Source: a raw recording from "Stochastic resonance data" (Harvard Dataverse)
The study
The authors patch-clamp single cells isolated from the rabbit sinoatrial node (the heart's pacemaker), inject sine-wave or noise currents of different amplitudes in current clamp (perforated patch), and image calcium, to examine the role of stochastic resonance in these cells.

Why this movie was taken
It is one of forty calcium recordings covering different stimulus amplitudes; some may be repeat trials on one cell. Here the listed stimulus is 25 pA white-noise current through the pipette at 10-20 s (frames 251-500), with none at 0-10 s (frames 1-250), the movie's own baseline. This timing and the frame rate are assumed, as no voltage trace exists for this recording. No drug is listed. Top panel: calcium indicator fluorescence (dye not recorded), grey, fixed contrast. Bottom panel: same field as smoothed dF/F, black 0 to white 0.50, relative values only; F is a slowly varying 25th percentile per pixel, so sustained changes may be muted. Movement or focus shifts also appear in dF/F. Each of 500 frames covers 40 ms (8 camera frames averaged, binned 2x2), so faster events are blurred. Pixel size unknown. Other cells or debris may be in view; straight horizontal steps or fine grids are probably camera artefacts.

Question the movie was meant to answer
What calcium activity does the cell show without stimulation and during injected noise, where and when, and does it differ between the two periods?

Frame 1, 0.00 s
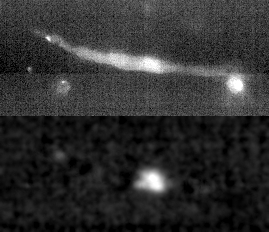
This is a single pacemaker cell from the rabbit sinoatrial node, a slender spindle tapering from a thicker middle into two thin ends; the round bodies nearby are probably dead cells or debris. In beating node cells, HCN and calcium currents carry the membrane to threshold. L-type channels then admit calcium, and ryanodine receptors across the sarcoplasmic reticulum release more, giving a transient throughout the cell. SERCA refills the store. Between beats, spontaneous local releases drive inward current through the sodium-calcium exchanger, helping the next depolarization. Some isolated cells do not beat and show only such local releases. The experiment asks whether small, random current can push this membrane to threshold and turn local release into cell-wide transients.

Before any current is injected, the cell is releasing calcium in only one region. Indicator fluorescence is high across the full width of the thick part, toward one end of it, while the rest of the cell stays near its baseline apart from a faint spot near the far thin end. An action potential should raise calcium along the whole length, so this is probably spontaneous store release, either a large local event or a wave caught partway. A single frame cannot show whether it is spreading or fading.

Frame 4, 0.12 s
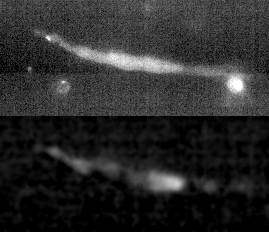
The release seen in the first frame was a calcium wave under way, not a fixed local event. Its front moved along the thick part toward the nearer thin end, while the region where it started dimmed behind it. The signal peaked about 40 ms in, then weakened as the front slowed at the taper. This fits calcium-induced calcium release, with ryanodine receptor clusters igniting their neighbours. Calcium behind the front probably falls through SERCA uptake and exchanger extrusion, with the channels closing.

A second, weaker rise began near the far thin end, at the faint spot noted earlier, and reached inward to the shoulder of the thick part while the first wave was still active. It is probably a separate release site. Slight cell movement may add to it, since one edge of that arm darkens. Exchanger current from the main wave could also have depolarized the membrane, but a full action potential is unlikely because the rise is staggered and uneven.

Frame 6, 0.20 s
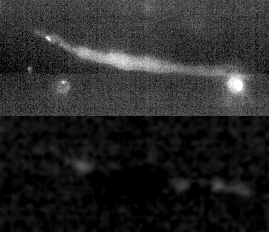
The calcium wave is dying out at the taper. Within 80 ms its signal at the start of the near thin arm fell from the brightest in the cell to a faint patch, with almost no further advance. Release there has probably stopped while SERCA and the exchanger remove calcium. Propagation may have failed because the narrowing cell has fewer release clusters, or because their stores were less full.

The thick part is now below its usual reference level. Uptake has probably brought cytosolic calcium to its low point between releases, although slight relaxation movement could also lower the signal. The second rise also faded, from the far tip inward, leaving a weak patch at the shoulder.

Weak, patchy calcium rises persist in the near thin arm. Faint spots were already there before the main wave faded, so they may be small independent releases rather than the wave continuing. No cell-wide transient followed, so this wave and the accompanying local release apparently did not trigger an action potential.

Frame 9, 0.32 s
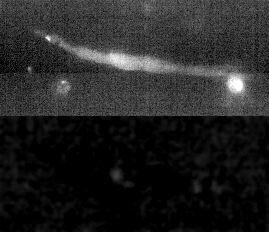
The cell has ended the first round of release and is apparently starting a new one. The patch at the far shoulder shifted slightly back toward the far tip within 40 ms, then faded by 0.28 s. The release at the taper also stopped, and the spots in the near thin arm held for one more frame before weakening to about the noise level. Most of the thick part is still below its reference level, consistent with SERCA and the exchanger keeping cytosolic calcium low while the store refills.

At 0.32 s a small, compact rise appeared in the middle of the thick part, having been absent 40 ms earlier. It is probably a local release from ryanodine receptor clusters whose store has recovered enough to fire. It also sits where resting fluorescence changes sharply, so slight movement could contribute. Whether it recruits its neighbours into another wave cannot be judged yet. The cell still shows no cell-wide transient.

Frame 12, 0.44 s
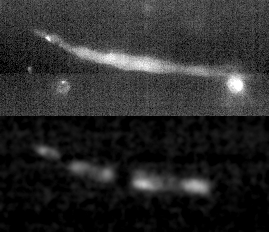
The cell has moved from a single release to calcium rising at several separate sites along almost its whole length. By 0.36 s the rise in the middle of the thick part had broadened, favouring real release, and further rises had appeared in both thin arms. At 0.40 s the middle site had dimmed and weaker rises lay on either side of it, as if the release had spread both ways along the store, though new independent sites could look the same. By 0.44 s the rises had strengthened and lengthened, and two were joined by a dim bridge, while the starting region had dropped back, probably refractory or emptied.

The near arm now releases strongly next to the taper. This began closer to the thick part than the spots that had just faded farther out, so it is probably a new release; its first sign may have been a faint spot there at 0.32 s.

Rises this close together suggest stores recovering on a similar schedule, perhaps aided by exchanger-driven depolarization. The staggered onset and the dark gap argue against an established action potential transient, although this could precede one.

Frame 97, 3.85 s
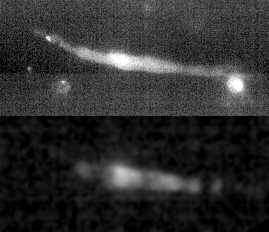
The cell is still cycling on its own store, without injected current. Since 0.44 s, release beside the near taper has mostly returned every 0.4-0.5 s, with one very weak round near 1.6 s, and around 2.8-3.0 s waves diverged from the thick part toward both arms. The round just seen recruited nearly the whole thick part, the most synchronously so far. SERCA and the exchanger had cleared calcium below reference by 3.53 s. Faint spots in the far arm preceded strong release by 3.69 s at the far shoulder and in the thick part near the taper. By 3.73 s these sites had brightened and joined. The middle peaked at 3.77-3.81 s and stays brightest at 3.85 s while the ends fade, so it probably fired slightly last, perhaps as two fronts met.

The middle, dark at 0.44 s, released alone at about 0.7 s, after the strong release next to it had faded and about 0.4 s after its own last release. That supports refractoriness as the cause of the gap.

The staggered start and weak thin arms favour coordinated store release. However, the thick part peaked within about 80 ms, so exchanger depolarization or an action potential may have helped synchronize it; calcium alone cannot show this.

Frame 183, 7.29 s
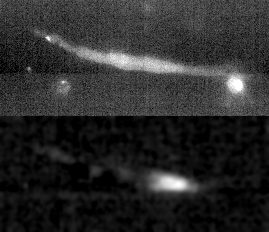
The cell is still driven by spontaneous store release, before any injected current. The round at 7.29 s is more local than the one at 3.85 s: release beside the near taper became about as strong, but averaged over the thick part the rise was only about half as large. Meanwhile, near 4.2-4.6 s, a strong wave had run from the thick part through the near taper and far along the near arm. The taper is therefore not a fixed block, and the failure there in the first round probably reflected local store state.

By 6.74 s a weak release had drifted from the middle toward the near taper; it faded in place by 6.9 s while the near arm released separately. The far shoulder then fired from 6.97 to 7.05 s, with weak rises near the other end. By 7.13 s the shoulder had dimmed and strong release occupied the middle of the thick part. It moved toward the near taper, peaking beside it at 7.25 s while the middle fell back, as in a calcium wave with SERCA and the exchanger clearing calcium behind it. The shoulder may have ignited the middle, but that handover is not resolved.

The far arm released separately from about 7.1 s and is now fading.

The near-synchronous filling at 3.85 s was therefore one variant, not a fixed sequence. Origin, extent and direction vary between rounds, probably because ryanodine receptor opening is random and store recovery uneven. Any effect of noise must exceed this variability.

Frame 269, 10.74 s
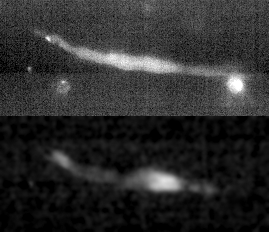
With noise current presumably on for about 0.7 s, the cell still cycles through staggered store release, much as it did at baseline. Before the noise, near 8.3-8.4 s, an outward and an inward wave had met at the near taper and both died, as expected when each runs into the other's refractory wake.

The first round overlapping the noise peaked beside the near taper at about 10.1 s. A weak near-arm wave, already present near the arm's outer end just before 10 s, crept inward and ended as a compact release at the taper around 10.35 s. By 10.30 s a slow release in the middle was also creeping toward the far shoulder. By 10.50 s the cell was almost quiet, consistent with SERCA and the exchanger having cleared calcium.

The creeping release dimmed but apparently reached the far shoulder, strengthened there by 10.58 s and ran on into the far arm. The middle and, faintly, the near arm fired again in parallel, and middle release moved toward the taper, peaking around 10.70 s. The two waves diverge, but the far one is probably a carry-over rather than a fresh start.

Noise depolarization opening L-type channels could have helped align the new starts, but the baseline round at 0.44 s was also multisite. The uneven onset and weak near arm give no clear sign of an action potential transient, so these rounds show no distinct noise effect.

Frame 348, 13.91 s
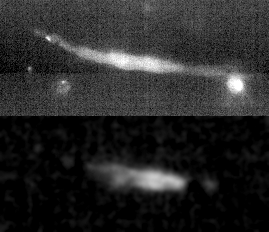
About 4 s into the presumed noise, the cell still cycles through local store release. The nearest approach to a cell-wide event in this interval came at about 11.1 s. Several sites from the far shoulder to the near arm rose together, filled the whole thick part within about 120 ms and ran into the near arm, leaving the far arm almost dark. Noise-driven L-type entry could have aligned them, but the baseline round near 3.8 s was larger and more synchronous.

The round before this one ended as release in the thick part contracted toward the near taper, reaching it by 13.59 s and fading after 13.63 s while the near arm dimmed. The far shoulder was already releasing, so the rounds overlapped.

At 13.71 s a small site appeared in the middle of the thick part. It broadened, then intensified toward the taper, exceeding the display range at 13.83-13.87 s. By 13.91 s the signal is weaker but longer, reaching the far shoulder, as if release had spread while SERCA and the exchanger cleared the peak. It stops at the taper, probably because clusters there fired late in the last round and are still refractory.

The dark far arm and nearly dark near arm argue against an action potential here. Baseline rounds were also strong and variable, about 0.45 s apart, so no noise effect is evident.

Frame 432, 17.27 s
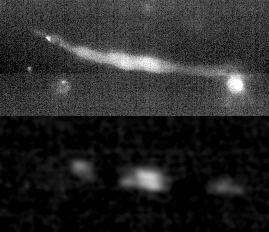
About 7 s into the presumed noise, the cell is still running staggered store release, with no uniform transient along its length. Waves travelled both ways: near 14.2-14.7 s one crept from the thick part toward the far arm, and from about 14.7 s a strong one crossed the near taper and was well along the near arm by 14.95 s, as another had at baseline. The stop at the taper at 13.91 s was therefore again temporary, as refractory or poorly filled stores would explain.

At 16.83 s ryanodine receptors had released strongly in the thick part next to the near taper, with a faint rise in the far arm. Release spread both ways by 16.87 s, then left the middle and ran into the taper, as in a calcium wave with SERCA and the exchanger clearing calcium behind it. A weak signal then crept along the near arm, so this wave faded with distance rather than halting.

By 17.07 s most of the thick part was quiet, but a small site persisted near the far shoulder and apparently drifted outward. By 17.23 s the region that led the last round was firing again, separately. That return, in roughly 0.4 s, resembles baseline timing and fits store refilling setting the pace; in beating rabbit node cells, refilling kinetics are also considered a major determinant of release timing (PMC3695077). A noise effect is still not evident.

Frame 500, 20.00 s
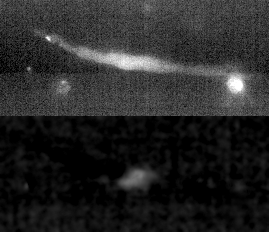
At the end of the presumed noise period, the cell still releases calcium as local waves. Release near 17.3-18.1 s was comparatively weak. A round near 18.4-18.5 s then filled most of the thick part and ran into the near arm, and from about 18.9 s another wave travelled outward through the taper. In the last full round the near thin arm instead launched a strong wave that travelled inward. A site in the middle of the thick part fired at 19.56 s and spread toward the far shoulder. By 19.68 s the near arm had begun releasing separately. Activity moved into the far arm by 19.80 s, while the near-arm wave crossed the taper, peaked in the adjoining thick part around 19.84-19.88 s, then weakened toward the middle. The taper can therefore conduct strongly in either direction, supporting local store state as the gate.

The middle is active again about 0.4 s after leading this round, with the signal recovering slightly at 20.00 s. Because the signal shifted steadily from beside the taper into the middle, the arriving wave probably recruited refilled clusters.

Near-simultaneous starts could reflect noise-driven L-type entry, but 0.44 s looked similar. The sampled rounds show no clear noise effect or action potential transient; a subtle change in rate or extent remains possible.

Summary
This sinoatrial node cell behaves as a local calcium oscillator, with no clear action potential transient. Ryanodine receptor clusters probably ignite neighbours by calcium-induced release, while SERCA and the exchanger clear calcium and reuptake readies the store. At baseline, a wave died at the taper by 0.20 s, several sites rose together by 0.44 s, nearly the whole thick part fired near 3.8 s, and strong waves crossed the taper outward from 4.2 s and met an inward one near 8.3-8.4 s. During presumed noise, release remained staggered: broad rounds at about 11.1 and 18.4 s, a stop at the taper at 13.91 s, and an inward near-arm wave before 20 s. Beside the near taper the cell released about every 0.45 s throughout (range about 0.3-0.7 s), though baseline included a few very weak rounds. Store recovery probably sets this pace, while random channel opening varies origin and direction. Exchanger-driven depolarization may help coordinate sites. The round near 3.8 s was the largest and most synchronous, so an action potential or depolarization contributing to it cannot be excluded.

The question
The movie answers the question partly. Without current the cell already shows vigorous, repeated local waves, and the same activity continues during noise, with no conversion to cell-wide transients. A typical round recruits about three quarters of the cell's length in both periods, with local peaks scattered by about 75 ms; two other cells of this dataset show transients along nearly their whole length with a scatter of about 10 ms. Beside the near taper I count 19 clear releases before 10 s and 23 after. The gap nearly closes, to 22 and 23, when the very weak baseline rounds near 1.6, 5.1 and 6.7 s are included, so the pace did not clearly change. Release size did not differ detectably between periods in the far shoulder, middle, taper or near arm. The last very weak round came more than 3 s before the noise, so its absence later may be drift. Slightly more activity at the taper and in the near arm during noise lies within round-to-round variation. One trial, assumed timing and no voltage trace cannot exclude a small effect.

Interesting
First, release beside the near taper sometimes alternates strong and weak, around 2-4 s and 8.3-10.2 s. Clusters may recover incompletely after a large release. I am fairly sure of the pattern, less of the cause; it could be tested by pairing fast line scans with a store-calcium dye.

Second, the taper conducts conditionally: an outward wave failed by 0.20 s, strong waves passed outward from about 4.2 and 14.7 s, and one travelled inward by 19.88 s. Because crossings occurred before the noise, current is not required. Local store state may gate coupling between arm and body. I am confident that conduction varies; local caffeine or calcium uncaging on either side, with receptor immunostaining, could separate store state from cluster density.

Third, the same edge of the thick part beside the near taper fired before the other by roughly 40-80 ms near 4.8 and 17.8 s. Waves may start beneath one membrane face or cross obliquely. The cell barely moved sideways, so movement is an unlikely cause, but two rounds are few; fast confocal imaging with a membrane marker would tell.

